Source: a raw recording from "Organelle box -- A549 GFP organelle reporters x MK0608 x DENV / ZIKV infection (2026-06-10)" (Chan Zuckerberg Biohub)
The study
Live A549 human lung adenocarcinoma cells carrying one GFP organelle marker and one mCherry virus reporter per well were imaged every 6 h, with or without dengue (DENV) or Zika virus, and with MK-0608 (an inhibitor of viral genome replication) or DMSO vehicle.

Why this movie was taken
It is one of 9 fields of well 010, uninfected with 30 µM MK-0608, a drug-only control for the infected and DMSO wells. Fields may overlap and are not independent replicates. Nobody chose it for what it shows. Top left: GFP-SEC61B (endoplasmic reticulum, ER), maximum projection that may not span the whole cell depth. Top right: label-free phase, one plane. Bottom left: mCherry pAL40, a DENV infection sensor; from general knowledge, such sensors are ER-anchored and enter the nucleus when cut by viral protease. Bottom right: merge, GFP green, mCherry magenta. Spinning-disk confocal, 0.352 µm per pixel; four frames at 0, 6, 12, 18 h after the first. When drug was added is not stated. Contrast is fixed, gamma 0.7; bright parts can saturate. Bleaching, drift and focus are uncorrected; cells may move, divide or detach unseen between frames.

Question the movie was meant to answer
Without virus but with MK-0608, what do the ER marker, the sensor's distribution and the cells look like over 18 h, and does anything change?

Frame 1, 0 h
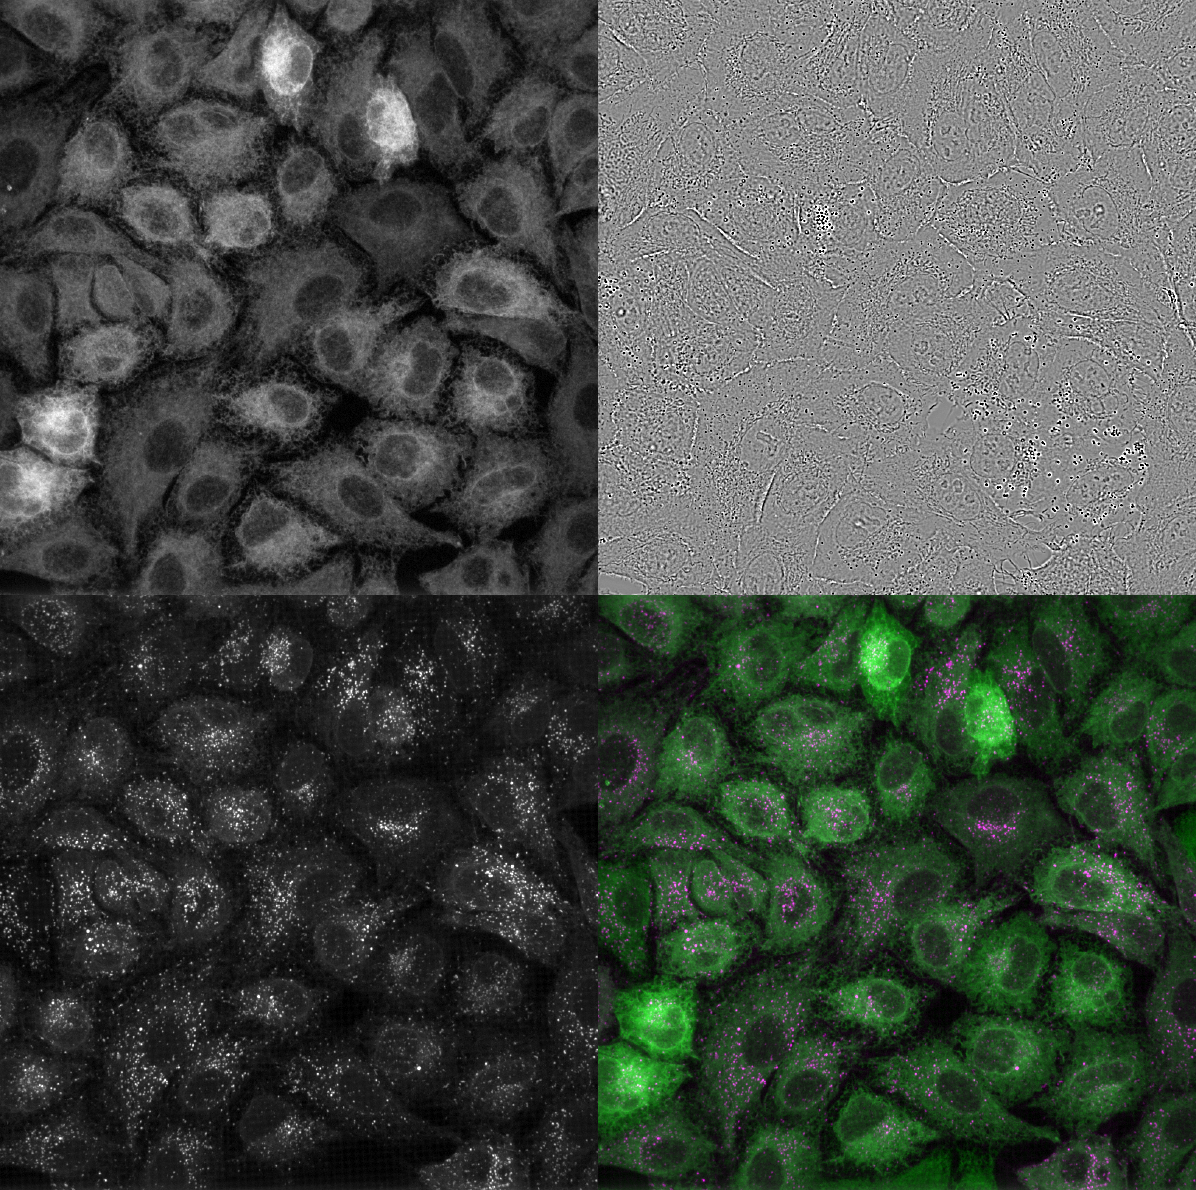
These A549 lung epithelial cells form a nearly confluent sheet in which GFP-SEC61B, a subunit of the ER's protein-translocation channel, marks the membrane network where secretory and membrane proteins are made. Flaviviruses remodel this same ER into replication sites, and their protease would be expected to cut the pAL40 sensor and send mCherry into the nucleus. MK-0608, a nucleoside analogue, targets the viral polymerase; with no virus here, the well tests whether the drug itself disturbs the ER, sensor or cells.

At the start the ER looks intact: it is dense around each nucleus, continuous with a visible nuclear envelope, and loosens into a reticular fringe at the cell edges. A few cells are far brighter, most simply because they express more marker, although rounder, thicker cells would also add signal in projection. The sensor gives no sign of cleavage, since nuclei stay dim in mCherry. Yet much of its signal sits in cytoplasmic puncta, often clustered beside the nucleus, rather than along the ER; these are probably endolysosomes, where acid-resistant mCherry can persist, though sensor aggregates are possible. Phase shows spread cells with distinct nuclei and nucleoli, plus local patches of refractile granules, perhaps lipid droplets or remnants of a dead cell.

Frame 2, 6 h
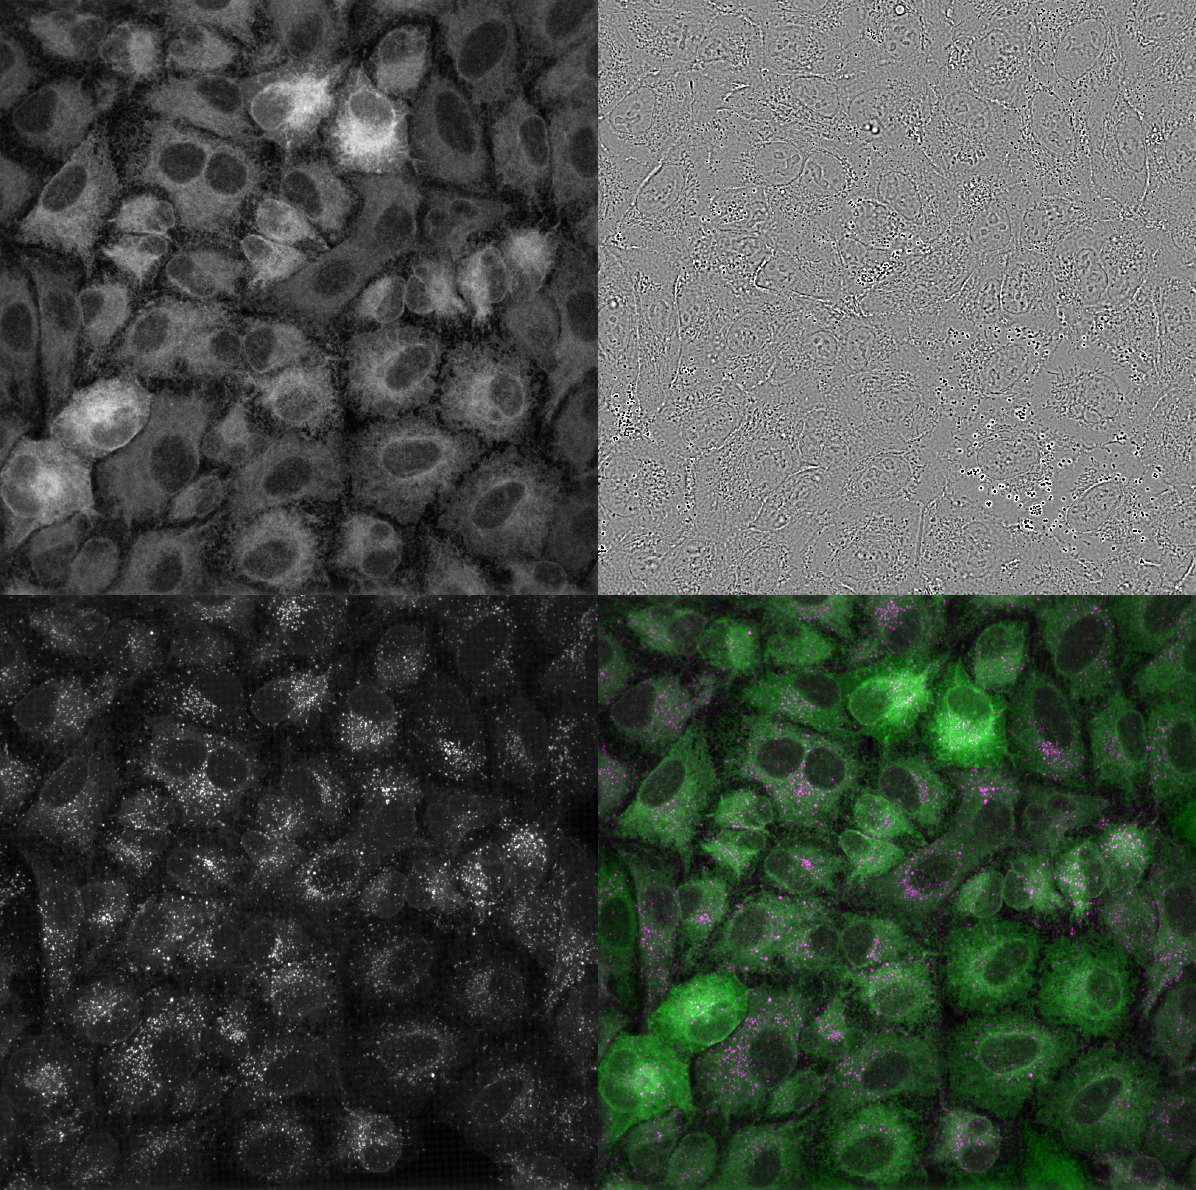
The cells appear to keep dividing and moving in the drug. Two compact, moderately GFP-bright cells near the middle of the sheet at 0 h have been replaced close by with two pairs of small cells of matching brightness, lying face to face like recent daughters; a further row of small cells suggests more divisions. Mitosis itself fell between frames, so lineage is inferred, but a complete proliferation block is unlikely. A large cell just beside those pairs now shows two clear nuclei in one cytoplasm; the cell in that place at 0 h already had two nuclear outlines side by side, so it is not a product of this interval.

The ER stays reticular, with sharp nuclear envelopes. The brightest cells have changed shape, one spreading noticeably, yet remain bright, which favours high marker expression over thickness. Sensor puncta still cluster beside nuclei that stay dim, with faint nuclear rims in some cells, as expected for some uncleaved, ER-anchored sensor. One group of refractile granules stays with a presumed daughter pair, suggesting that they are inside or attached to cells.

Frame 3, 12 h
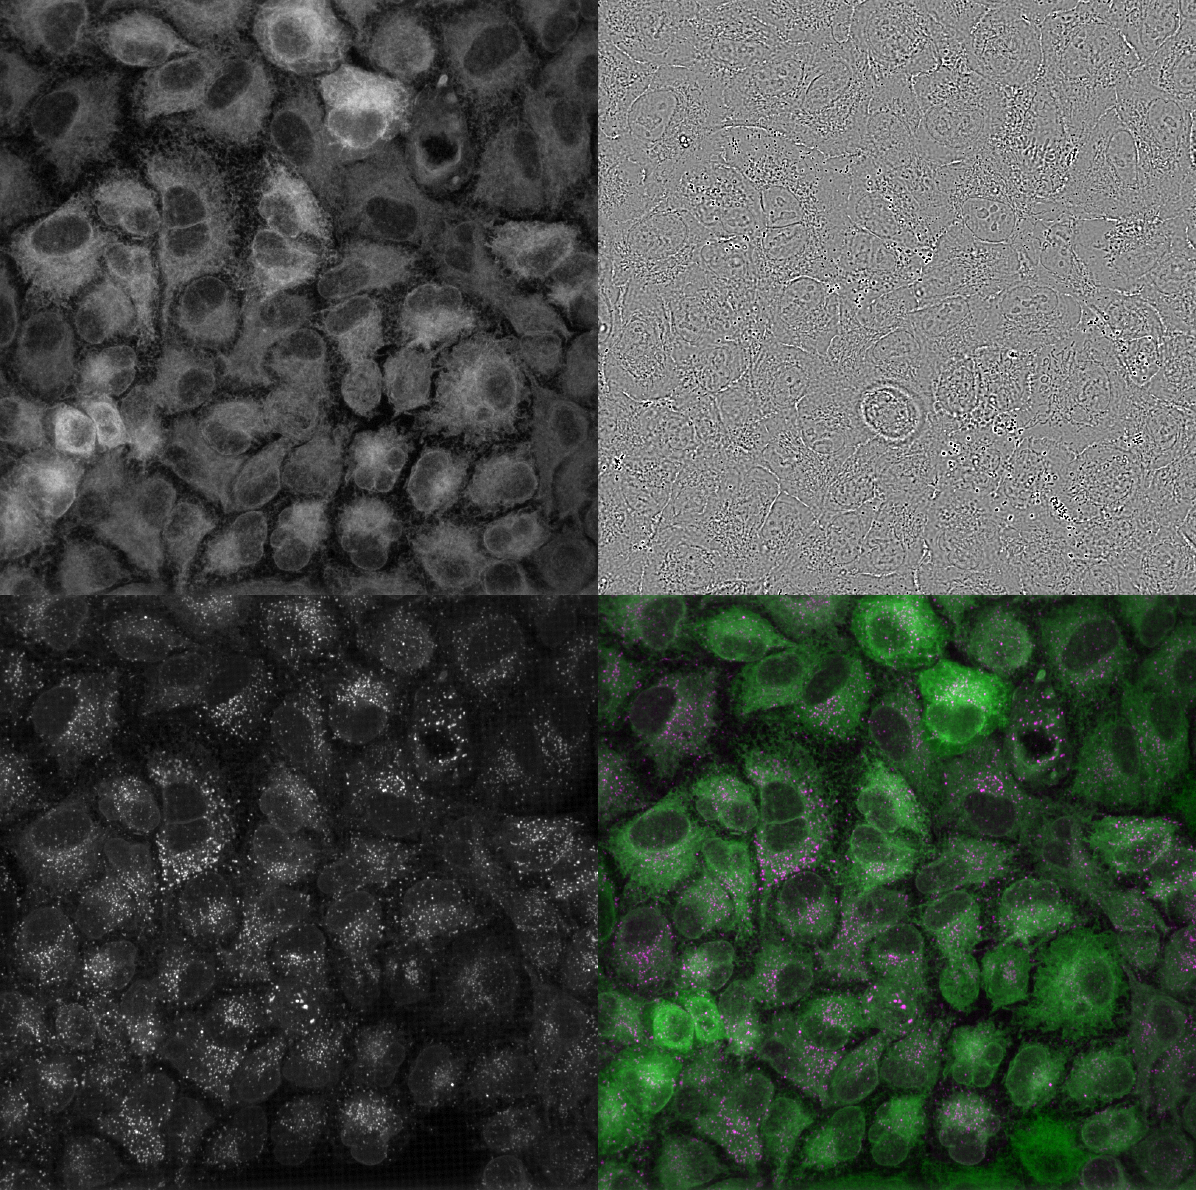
The A549 cells continue to proliferate in the drug. A very GFP-bright spread cell has been replaced by two small, rounded, equally bright cells pressed together, most likely its daughters. Nearby, a large cell with strong ER signal and little sensor has given way to two small cells with the same balance, and small cells now fill much of that side of the sheet, so several divisions are likely. The matching pair from 6 h has spread, as daughters do on re-entering interphase, whereas the binucleate cell keeps both nuclei in one cytoplasm.

Two cells stand out. One has dim ER wrapped in layers around a ragged gap, about 12 by 9 µm, that lacks both a smooth envelope and the ER signal found over interphase nuclei; sensor is excluded from it too. This fits open mitosis, when the nuclear envelope breaks down (PMC3501164) and ER surrounds the condensed chromosomes, and short streaks there in phase may be those chromosomes. Small GFP-bright blobs at its edge leave degeneration possible. The other cell is rounded and haloed in phase, with a few unusually coarse sensor clumps but no chromosome-shaped gap in the ER signal there, so it is more likely detaching or dying than in mid-mitosis, although overlap with the sheet could hide such a gap. Neither establishes drug toxicity.

Elsewhere the ER remains reticular with intact nuclear envelopes, and sensor stays in cytoplasmic puncta outside dim nuclei, giving no sign of cleavage.

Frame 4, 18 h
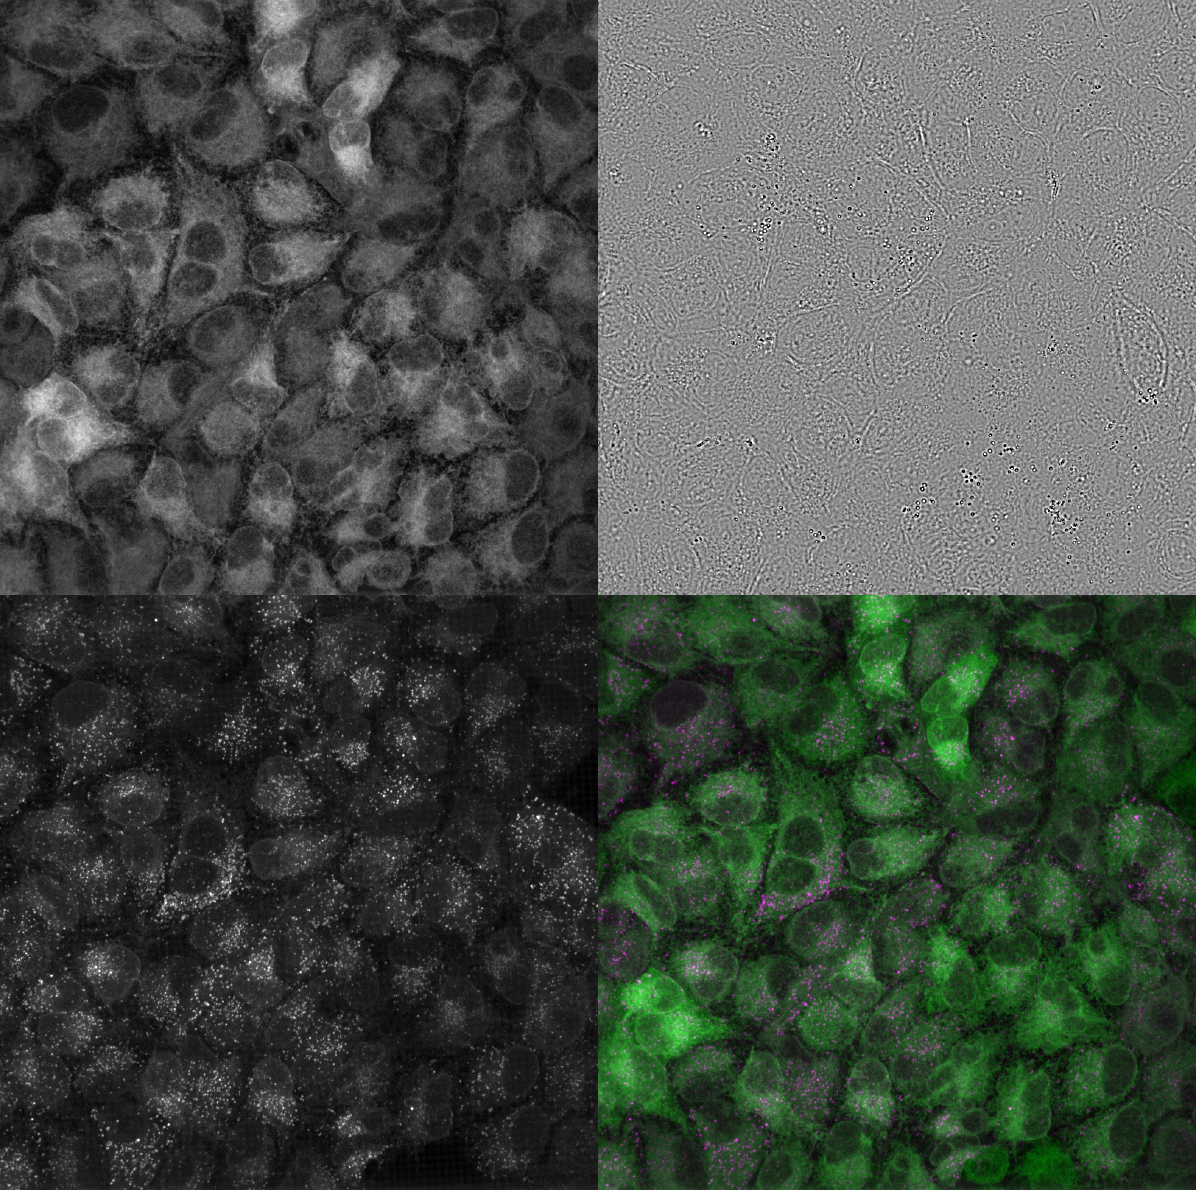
The A549 cells are still dividing at the end of the recording. Two very GFP-bright cells at the upper edge of the sheet have each been replaced nearby by a pair of smaller bright cells, most likely daughters, one of them partly outside the field. The bright rounded pair from 12 h has spread, supporting a return to interphase. Where the cell with the ragged void stood, two neighbouring cells now share its dim ER, each with a closed nuclear envelope and with sensor puncta gathered beside the nucleus instead of scattered, so mitosis now looks much likelier than degeneration. The haloed round cell is gone from its place, its fate unclear, and a different, spindle-shaped refractile cell has appeared near one edge.

The binucleate cell still keeps both nuclei. In small, crowded cells the ER is thicker on one side of the nucleus, but it remains reticular with continuous nuclear envelopes; fainter nuclear outlines in phase are therefore probably focus. Sensor stays punctate outside nuclei no brighter than at 0 h, without sign of cleavage.

Over 18 h the field goes from roughly 50 cells to roughly 75, and the drug causes no obvious ER collapse, nuclear sensor shift or widespread death, although slower division would need cell counts in the DMSO wells to detect.

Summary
A549 lung epithelial cells use the ER to make membrane and secretory proteins, and flaviviruses build their replication sites on it. MK-0608 targets the viral polymerase, so uninfected cells should show only its side effects. At 0 h the sheet was nearly confluent, with reticular GFP-SEC61B continuous with nuclear envelopes. Sensor lay mostly in cytoplasmic puncta outside dim nuclei.

By 6 h matched pairs of small cells had replaced compact cells in the middle of the sheet, implying division between frames. At 12 h a very bright cell had given way to a rounded pair, which spread by 18 h, and two more bright cells gave way to likely pairs between 12 and 18 h. The sheet became more crowded with smaller cells, from roughly 50 to roughly 75 in the field by eye, though movement into the field may contribute. A cell with a ragged ER void at 12 h was probably in mitosis, since two enveloped cells with the same dim ER stood there at 18 h; a haloed round cell vanished by 18 h, fate unknown.

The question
Largely answered for gross effects. All four frames show a reticular ER with continuous nuclear envelopes in interphase cells, and sensor that stays punctate around dim nuclei, so the drug causes no obvious ER collapse or cleavage-like sensor shift in this field. Companion fields give this meaning. In a dengue-infected DMSO field the same sensor filled most nuclei by 12–18 h, about four times brighter than nuclei here, and ER massed beside them, so a shift would have been seen. Two uninfected DMSO fields show similar puncta, lobed nuclei and one-sided ER in crowded cells, so none of these needs the drug. At least one GFP-positive cell at the lower edge carries almost no sensor and could not report cleavage.

What changes is the cell population: probable daughter pairs at 6, 12 and 18 h and rising crowding argue against a complete proliferation block or widespread death. The movie cannot show whether division is slowed or whether subtle ER differences exist. Those need cell counts in DMSO wells, the time of drug addition and independent wells.

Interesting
Sensor puncta cluster beside nuclei in every frame, with only faint nuclear rims. They are probably endolysosomes holding mCherry after ER turnover, as mCherry is known to stay fluorescent in lysosomes (PMC3931630), although aggregates are possible; confidence is moderate. LAMP1 or LysoTracker co-imaging, and blocking ER-phagy, would test this.

One large cell has two nuclei in every frame, overlapping or touching but never separating into two cells, and from 12 h its puncta gather along one flank. Several smaller cells have lobed or paired nuclear outlines. Binucleation is fairly secure and predates the recording, but its origin is unknown: failed cytokinesis, fusion or ordinary A549 aneuploidy. Overlap could mimic some of the smaller outlines. DNA and membrane labels, frames every 5–10 min and DMSO counts would show whether the drug matters.

Refractile granules are densest in one region of the sheet, and appear fewer and more scattered by 18 h. They could be lipid droplets, lamellar body-like organelles or debris being cleared; confidence is low, because phase focus also worsened at 18 h, here and in other fields of this well. BODIPY staining and phase z-stacks would distinguish these.

